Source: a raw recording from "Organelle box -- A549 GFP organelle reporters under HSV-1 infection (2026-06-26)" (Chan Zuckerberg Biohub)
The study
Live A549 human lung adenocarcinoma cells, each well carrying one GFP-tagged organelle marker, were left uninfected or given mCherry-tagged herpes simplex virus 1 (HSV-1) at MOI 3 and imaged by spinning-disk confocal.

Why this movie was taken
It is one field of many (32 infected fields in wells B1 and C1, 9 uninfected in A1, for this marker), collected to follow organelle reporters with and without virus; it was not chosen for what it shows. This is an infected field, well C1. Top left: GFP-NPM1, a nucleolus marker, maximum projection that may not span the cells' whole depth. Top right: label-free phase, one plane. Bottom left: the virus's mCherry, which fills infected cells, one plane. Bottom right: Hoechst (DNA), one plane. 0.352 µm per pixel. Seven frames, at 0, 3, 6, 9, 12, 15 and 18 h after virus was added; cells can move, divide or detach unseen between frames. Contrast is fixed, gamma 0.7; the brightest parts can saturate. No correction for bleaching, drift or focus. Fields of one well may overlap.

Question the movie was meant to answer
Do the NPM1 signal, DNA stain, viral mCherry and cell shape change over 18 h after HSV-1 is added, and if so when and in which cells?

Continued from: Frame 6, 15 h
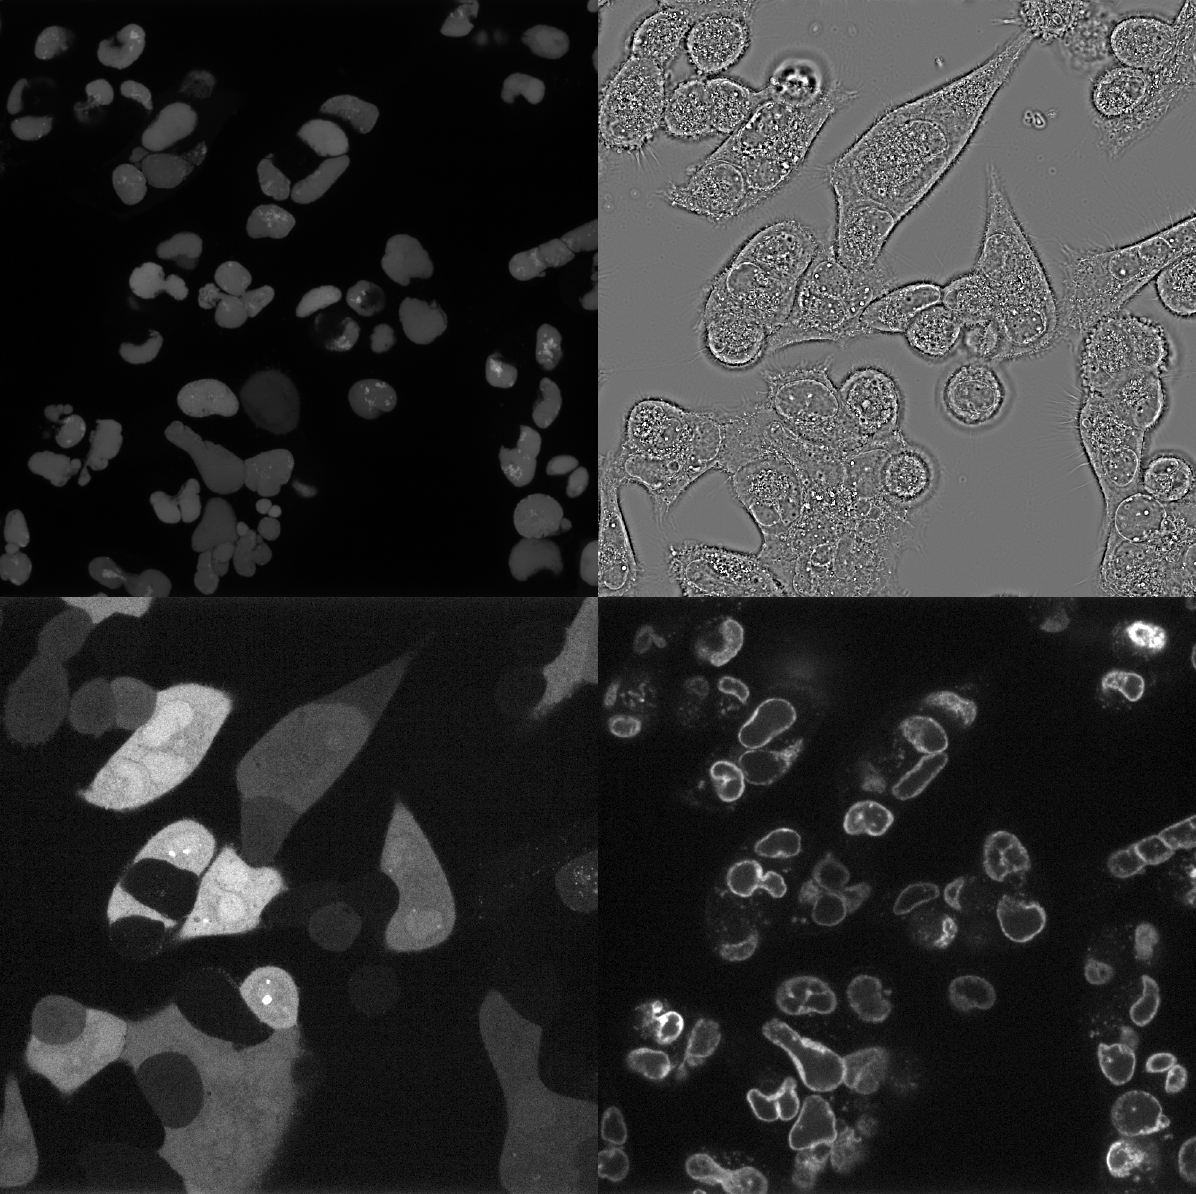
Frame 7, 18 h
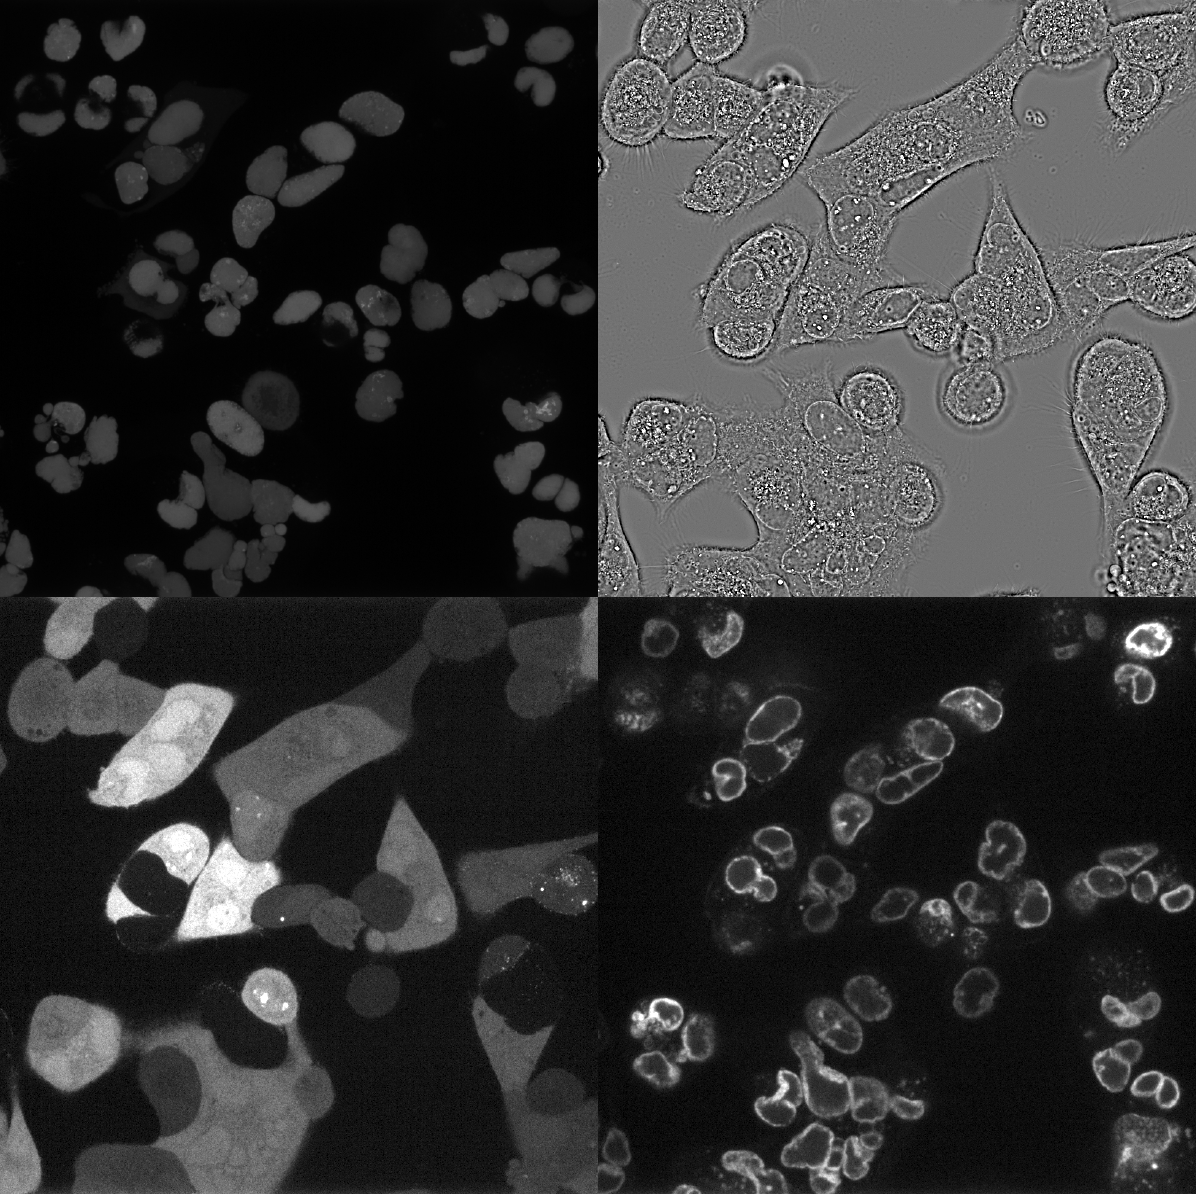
Infection is now in a late, cell-wide phase, and NPM1 escape from nuclei has become clearer. In the first positive cell, the trace of cytoplasmic GFP-NPM1 seen at 15 h has strengthened until it outlines the whole cell, although its nuclei keep hollow DNA outlines. The mCherry-dark cell at left has newly done the same, abruptly since 15 h, so bleed-through from mCherry cannot explain it there. In the rounded, foci-bearing cell, NPM1 is now dimmer over the nucleus than in much of the surrounding cytoplasm. That makes three cells with intact-looking DNA rims, favouring a leaky envelope or NPM1 export over mitosis. The dark cell is probably infected with little or no reporter expression, though uninfected damage remains possible.

Viral expression still spreads: rounded cells at upper left and several at right have brightened. The formerly kidney-shaped nucleus now contains mCherry foci, and the cell at the right edge, already speckled at 15 h, holds more, probably viral protein assemblies or aggregates. By contrast, an mCherry-dark cell at lower right retains clumped NPM1, so nucleolar loss is still not universal. Most cells remain attached, so nuclear reorganisation has preceded any widespread detachment or lysis.

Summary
HSV-1 replicates in the nuclei where A549 cells build ribosomes, so viral growth competes with chromatin and nucleoli for space and machinery. From 0 to 3 h no cell expressed detectable mCherry, and NPM1 stayed condensed in most nucleoli, although some nuclei were already diffuse, lobed or fragmented, partly from recent mitosis. By 6 h one cell was clearly positive and two were barely so, while many cells retracted and nuclear GFP-NPM1 dimmed; at least ten cells were positive by 9 h and most of the field by 15 h. From 6 h in rare nuclei, and increasingly at 9–15 h, chromatin moved to thin rims around DNA-poor interiors, and NPM1 spread through the nucleoplasm. Expanding replication compartments probably displaced the chromatin, while altered rRNA synthesis or viral proteins such as UL24 (PMC3019417) may have dissolved the NPM1 condensate. Rims could precede NPM1 dispersal; the reverse order is unproven, since some nuclei were diffuse from the start. By 15–18 h, three cells also had NPM1 in the cytoplasm around apparently intact DNA rims. Mitoses were seen at 3 and 6 h but not later, whereas uninfected fields kept dividing. Most cells stayed attached, so nuclear remodelling preceded any widespread lysis.

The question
The movie answers this largely. All four features changed. Viral mCherry appeared asynchronously from 6 h and brightened through 18 h. DNA rims began in a few nuclei at 6 h, were clear at 9 h and widespread by 12–15 h; NPM1 dispersed mainly between 9 and 15 h, and 15–18 h adds cytoplasmic NPM1. Diffuse NPM1 is a poor infection marker alone, since it occurred at 0 h. The DNA rim is more specific, being rare in uninfected fields, but does not match mCherry cell by cell: at 12 h it was about as common in mCherry-negative nuclei. Retraction began by 6 h, mostly in mCherry-negative cells. Three uninfected fields showed no mCherry, kept nucleolar NPM1 and closed their gaps, while infected fields from both wells changed alike, so virus exposure is the likely cause. Nuclear GFP-NPM1 fell by more than half here but by at most about 15% in the uninfected fields, so bleaching explains little of it; reduced host protein synthesis, or a maximum projection under-reporting dispersed protein, may. Three-hour gaps limit timing and tracking.

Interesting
1. At 6 h, nuclei inside one mCherry-positive outline differed: one was hollow with even NPM1, while smaller ones kept nucleoli until later. Remodelling may depend on viral genomes reaching each nucleus. Confidence is moderate, because the even nucleus resembles one lying outside the cell at 3 h, so overlap or fusion is possible. At lower left, one even mCherry level also came to span at least five nuclei by 12 h. Labelled viral genomes or ICP8, with a membrane marker, would test both.

2. The mCherry-dark cell at left developed a hollow nucleus by 12 h and cytoplasmic NPM1 by 18 h. It may carry virus without reporter expression, or be damaged by its neighbours. I am confident of the pattern, less so of infection. Staining for ICP4 and ICP8 would decide; a lamin marker and an export inhibitor would separate leakage from export.

3. From 12 h, and clearly at 15–18 h, NPM1 formed crescents beside round dark regions in several nuclei, notably in rounded cells at upper left. A cytoplasmic structure may indent the nucleus, or a nuclear domain may exclude NPM1. The shape is clear, the cause uncertain. Z-stacks with lamin, ICP8 and capsid markers would distinguish them.

